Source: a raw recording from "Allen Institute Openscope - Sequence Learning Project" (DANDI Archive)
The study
Head-fixed mice on a running wheel passively watch three 2 s natural movie clips (A, B, C) while two-photon microscopy images four visual cortical areas at two depths each. It asks whether cortical neurons come to predict a learned sequence, and whether this is common to several areas.

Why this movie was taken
It is one of many recordings, not chosen for its content. Awake male mouse 686381 (119 days, Cux2-CreERT2;Camk2a-tTA;Ai93) is in a training session with no earlier one on record, about 45 min in, at repeats 449-459 of 500 of A-B-C. Upper-layer excitatory neurons of primary visual cortex, 173 µm deep, express GCaMP6f, which brightens when a cell fires. Left: fluorescence. Right: the same field as dF/F against each pixel's median in the clip, black 0% to white +48%; flickering speckle is noise. Clips run back to back without grey (C 0.8 s, A 2.8 s, B 4.8 s, and so on). Running was recorded mainly at about 6-18 s and 21-30 s, with little afterwards. 142 frames over 59.32 s (about 0.42 s each, 4 raw frames averaged, so fast events are blurred); 1.2 µm per pixel, each panel about 385 µm wide. Motion-corrected by the authors, cropped, shrunk and smoothed; no bleaching correction stated.

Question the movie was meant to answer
Which cells change in fluorescence, when, and is there any relation to the clips or to running?

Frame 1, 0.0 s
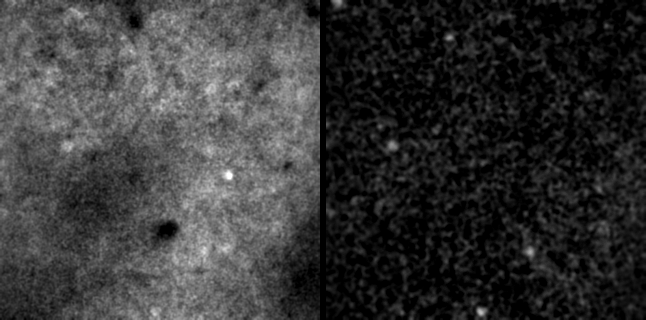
These are layer 2/3 pyramidal neurons in primary visual cortex, embedded in a neuropil of their own dendrites and axons. Visual drive arrives through thalamus and layer 4 and is combined with local recurrent input, feedback from higher areas and state signals such as those tied to running. When a neuron fires, calcium enters and GCaMP6f brightens quickly, then fades over a few hundred milliseconds, so the signal reports recent spiking indirectly. In other work, such cells respond sparsely and selectively to natural movies, and running often raises their gain. After hundreds of A-B-C repeats, a cell could follow one clip, anticipate the next, track running or fire spontaneously.

Right now the population is mostly quiet, during the last part of clip B and before the main running bout. Only about five compact, roughly soma-sized spots stand above their own medians, including one left of centre and one near the lower edge; these are probably recently active cells, though a single frame cannot show when they began firing or why. The brightest cell in raw fluorescence is near its median, so its brightness reflects high baseline indicator, not a burst now. Sharp dark gaps are probably blood vessels, and the broad dim zones probably shadows of vessels above.

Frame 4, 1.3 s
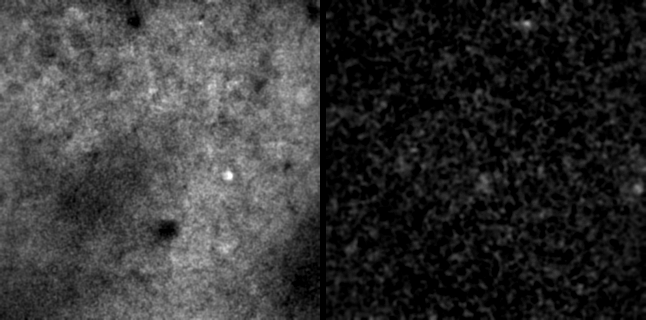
The active set of neurons turns over completely, as expected of sparse layer 2/3 firing in which each cell fires briefly and then falls silent. All the cells lit at the start have dropped to near their medians by the next sample, about 0.4 s later. That fits the end of short calcium transients, with the indicator clearing quickly, rather than sustained firing. Different cells brighten only faintly or singly through the end of clip B.

By 1.3 s, about half a second into clip C, a small source near the top edge and a cell at the right edge stand out, with a broader, weaker glow near the centre. The faint signal across the tissue also rises by about 6% after a dimmer spell around 0.4-0.8 s. This could be neuropil responding to the new clip, but it was similar at the start, during B, so fluctuating background activity is an alternative. One transition cannot establish clip tuning, and the main running bout has not begun.

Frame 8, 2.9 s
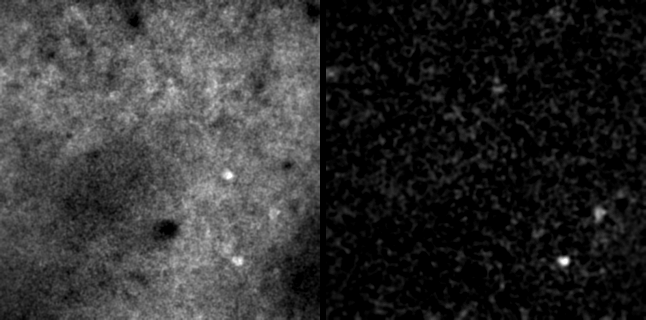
A small group of layer 2/3 neurons fires almost together partway through clip C, and other cells then take over. At 1.7 s, about 0.9 s into the clip, one neuron left of centre and two near the left edge brighten strongly, with weaker signals in a few others. A faint strand leaving the brightest soma is probably its dendrite carrying calcium. The surrounding neuropil also rises at 1.7 s, to about 11% above its median, and falls by 2.1 s, consistent with a brief shared input, visual or internal.

The brightest cell fades to a trace by 2.5 s, as expected when firing slows and GCaMP6f releases calcium. A lower-left cell appears at 2.1 s, and one near upper centre flashes at 2.5 s, then is nearly gone. At 2.9 s two lower-right cells light up. Clip A began only about 0.1 s earlier, so their firing could reflect late C, early A, anticipation or chance. All this precedes the main running bout; only repeats can test clip locking.

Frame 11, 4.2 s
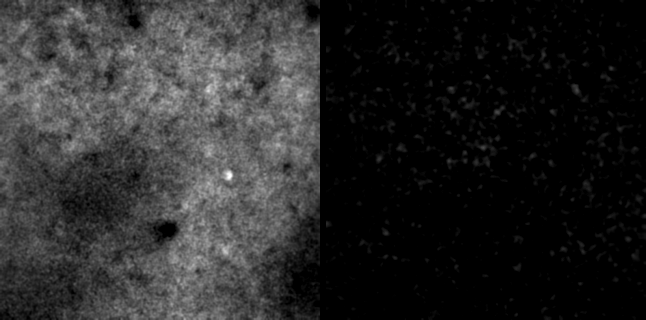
The lower-right neurons keep firing into clip A, then the whole field goes quiet. At 3.4 s, about 0.6 s into A, both cells are still bright and a third lights up nearby. GCaMP6f would have dimmed noticeably over that time, so the pair probably kept spiking after the change of clip; a leftover response to late C is now less likely, though A drive, recurrent input and chance all remain possible.

By 3.8 s all three are back near their medians, and no soma stands out at 4.2 s. Such a steep, shared drop fits firing that stopped together soon after 3.4 s. The neuropil also falls, to about 7% below its median by 4.2 s and most clearly in the lower half, which suggests weaker shared input. The constitutively bright cell stays visible with no dF/F signal. This lull comes mid-clip and before the main running bout, so continuous visual input alone does not keep these cells active.

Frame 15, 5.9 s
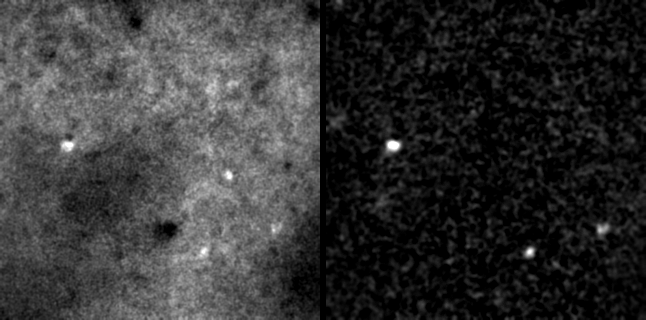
The cortex comes out of its lull in two steps: a weak rise across the neuropil, then strong firing in a few neurons. Late in clip A, at 4.6 s, several scattered cells brighten slightly, and most have faded by 5.0 s, just after B begins. By 5.5 s the signal has risen across much of the field, consistent with many dendrites and axons becoming more active.

At 5.9 s, about 1.1 s into B, a neuron on the left that was silent at 5.5 s passes the top of the dF/F scale, so it probably fired a burst of spikes. A lower neuron that was faint at 5.5 s is now bright, and a third lights up near the right edge. A delayed response to B would explain this, but running begins at around 6 s, so arousal or motor-related input just before movement is equally plausible. The fine tissue texture away from these cells does not change, so the diffuse rise is unlikely to be a focus shift.

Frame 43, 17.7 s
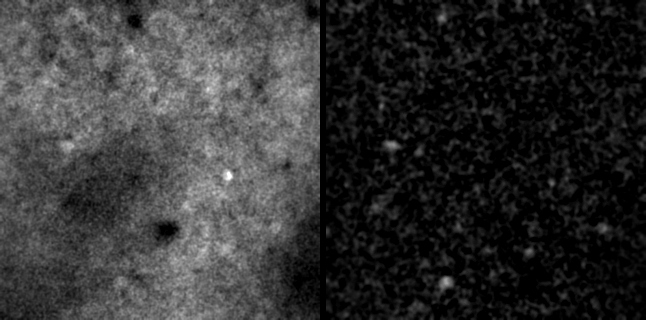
Several layer 2/3 neurons fire again at the same point in clip B, so their activity follows the movie more closely than the running. The left neuron that was very bright at 5.9 s is bright again at 11.8 s and weakly active at 17.7 s, each about 1 s into B, and so is the lower neuron seen at 5.9 s. Both are near their medians through most of the intervening C and A samples, despite running. This weakens the earlier idea that movement onset drove them. The diffuse neuropil signal is higher in all three B samples, but it rises by about 5% early in C too (7.2-7.6 s), so this shared visual or recurrent input is not peculiar to B.

Other cells take turns between: a lower-left neuron at the change from B to C (6.7, 13.0 s), a left-edge neuron about 1.1 s into C, an upper-centre one late in C, then lower-right cells early in A before another mid-A lull, broadly echoing the first cycle.

The weaker B response now could reflect variable spike number, adaptation, changing state or slightly earlier sampling. Fixed clip order cannot separate B drive from learned sequence timing.

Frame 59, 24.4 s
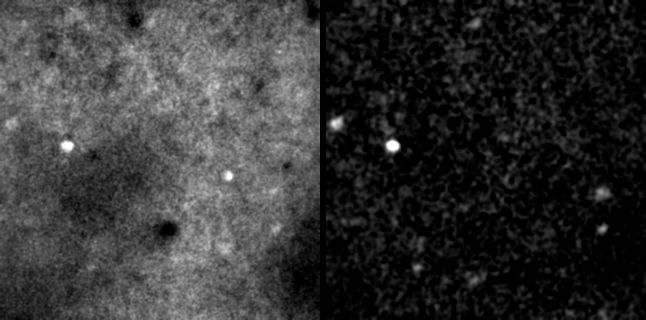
The population steps through a fourth C-A-B cycle in nearly the same order, even though running stops at about 18 s and resumes at about 21 s. The left B neuron, faint at 17.7 s, reaches the top of the scale by 18.1 s, as running ends, so its B response had been caught early and was not weak. Partway through C (19.8 s), a left-edge neuron lights up again, with strong firing in the cell left of centre and one near the top edge. Early in A (21.0 s) the lower-right group takes over. By 21.9 s almost no soma stands out, so the A lull returns even during running.

Late in A (22.7 s) a lower-left cell and one of the lower-right cells fire. In B, the lower cell seen at 17.7 s is active by 23.1 s, 0.3 s into the clip, along with a broad neuropil rise. By 24.4 s it has faded, while the left B neuron, bright since 23.6 s, is beyond the scale. These two cells therefore seem to prefer different moments of B, probably different image content. A right-hand B cell peaks at 24.0 s, brighter than in any earlier B, so running may raise gain in some cells.

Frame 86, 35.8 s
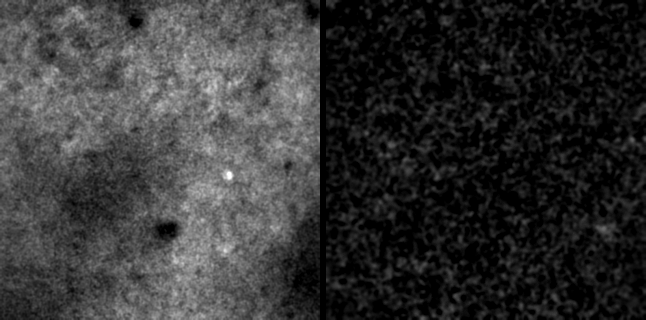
The B-evoked rise in neuropil survives the end of running, but the individual neurons that usually fire with it respond only weakly. Now, 1.0 s into B, the diffuse signal is up by about 5% across much of the field, as in earlier Bs, so shared input probably still arrives. Yet the left B neuron stands only about 8% above its surroundings, the right-hand one about 11%, and the lower one is silent. At 29.9 s, near the end of running and at a similar point in B, the left and right-hand cells reached about 27% and 39%, and the lower one was active.

Reduced gain at rest would explain this by cutting spike number, but trial variability, adaptation or a delayed response remain possible. Sampling too early is a weaker explanation, since the left cell was bright at this phase at 11.8 s.

Stopping does not silence everything. The cell left of centre and left-edge cells fire in C (31.6-32.0 s), the upper-centre cell fires strongly late in C (32.4 s), one lower-right cell is strong early in A (33.2 s), and the mid-A lull returns (33.7 s). A lower-left cell fires from late A into early B.

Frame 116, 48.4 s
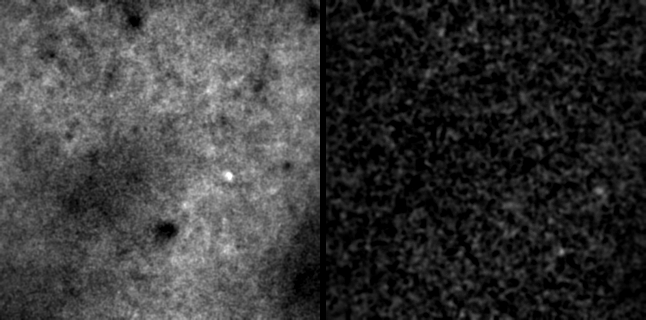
With the mouse mostly still, V1 neurons still step through the movie in a familiar order, so the sequence does not need running. At 42.1 s, 1.2 s into B, the left and lower B neurons fire moderately, with a strong neuropil rise. About 1 s into C (43.8 s), a cell left of centre and two at the left edge fire together, matching the trio at 1.7 s. The upper-centre cell follows late in C (44.6 s), then two lower-right cells fire strongly as A begins (45.0 s) and fade by 45.4 s. Such repeated timing argues against chance firing.

Late A now recruits a larger group, including lower-left and upper-left cells (46.3 s), probably through variable recurrent or internal drive. Most drop out as lower and right-hand cells take over by 0.3 s into B.

Neuropil rises by 47.5 s and stays up now, 1.6 s into B. The left B neuron fired weakly and briefly at 48.0 s and has already faded; at this phase during running (24.4 s) it was bright beyond scale. It has therefore answered every B, at rest with about 14-23% peaks, so rest seems to weaken its spiking without abolishing it. Since some C and A cells still respond strongly, any loss of gain at rest is not uniform.

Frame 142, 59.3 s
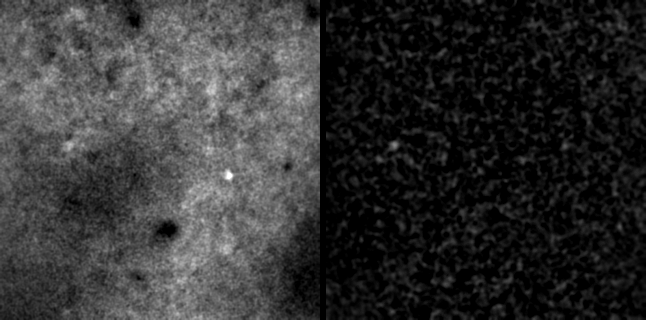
The population runs through its sequence once more with the mouse nearly still, and its B response is again present but modest. At 53.9-54.3 s, 1.0-1.5 s into B, neuropil is up by about 10% and the left B neuron reaches about 19%, well below its peaks in most running cycles. The right-hand B cell stays silent; a different cell, about 45 µm from it, fires at 54.3 s, late in B as at 48.4 s. The left B neuron brightens again now, 0.4 s into the next B, as neuropil rises. It has fired in every B, more strongly in all five that overlapped running than in any at rest, so running or the arousal that goes with it probably raises its gain while the movie sets its timing.

In C, top-edge and left-of-centre cells fire first (55.5 s), resembling 19.8 s, then the upper-centre cell fires strongly near the end (56.4 s). Lower-right cells follow early in A (57.2 s), one about 25 µm from the late-B cell yet active in a different clip. The mid-A lull returns by 58.1 s.

Across ten cycles, sparse firing follows movie time more closely than running. Only changing or omitting clips could separate visual drive from learned prediction.

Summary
Layer 2/3 pyramidal neurons in V1 combine visual drive with local, feedback and state inputs. GCaMP6f reports their recent spiking. Over ten C-A-B cycles, small groups fired briefly in turn instead of the population brightening together. A cell left of centre fired about 0.6-1.3 s into C and the upper-centre cell from 1.4-1.8 s into C, each in all ten cycles; left-edge cells often joined the first (1.7, 43.8 s). Lower-right cells fired as A began (2.9, 21.0, 57.2 s), at least one of them in all ten. Mid-A was quiet (4.2, 21.9, 58.1 s). Neuropil rose by about 5% on average around 0.5-1.5 s into B, less consistently early in C, and sank in A. The left B neuron fired in every B, from 0.0 to 59.3 s, with peaks of about 27% to beyond the scale in the five Bs that overlapped running and about 14-23% in the others. The right-hand and lower B cells were less regular.

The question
Mostly answered for the clips. Each of these cells keeps one place in the movie, and the order persists at rest. Fixed order cannot separate visual tuning from prediction here, but a recording of this field in the same mouse a day earlier, with clips and grey in random order, helps: the left-of-centre C cell fired in all eight C presentations, after grey, A or B, and other cells kept their A or B preference. Clip content is therefore enough to drive them; an added predictive part is not excluded. Running is partly answered. No cell followed running throughout, and the neuropil rise in B was no smaller at rest. The left B neuron was stronger in every running cycle, and its weak first response (0.0 s) came before the main running bout, so a steady decline does not explain this. In other work, locomotion increases visual responses of V1 pyramidal cells (PMC5030095). The effect was not uniform: C cells were strong at 1.7 and 2.5 s and A cells at 51.3 s, with the mouse nearly still. Two bouts are too few to settle it, and pupil-linked arousal was not given.

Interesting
1. Neurons keep their timing but vary their strength. The upper-centre cell is weaker at 44.6 and 50.5 s, then strong at 56.4 s, still at rest. In other work, V1 responses to a repeated natural movie are episodes fixed in time but variable in gain across weeks (PMC8397750); here strength changes within a minute. Timing is near certain at this resolution; the cause is a guess. Test with faster imaging and pupil tracking.

2. Neighbours roughly 20-25 µm apart prefer different clips: one lower-right cell fires around A onset (2.9 s), the right-hand B cell (24.0 s) and another nearby late in B (54.3 s). The same preferences appear at these positions in the random-order recording, so they are very probably separate cells. This fits the largely intermingled, weakly clustered tuning of mouse V1 (PMC4974656). Test with receptive-field mapping.

3. Mid-A silences nearly all visible cells, and neuropil falls too. Weak image drive, active inhibition or adaptation could cause this. The recurrence is fairly certain, though a few cells fire late in A (46.3 s); the mechanism is unknown. Test by playing A alone or reordered, while imaging interneurons.

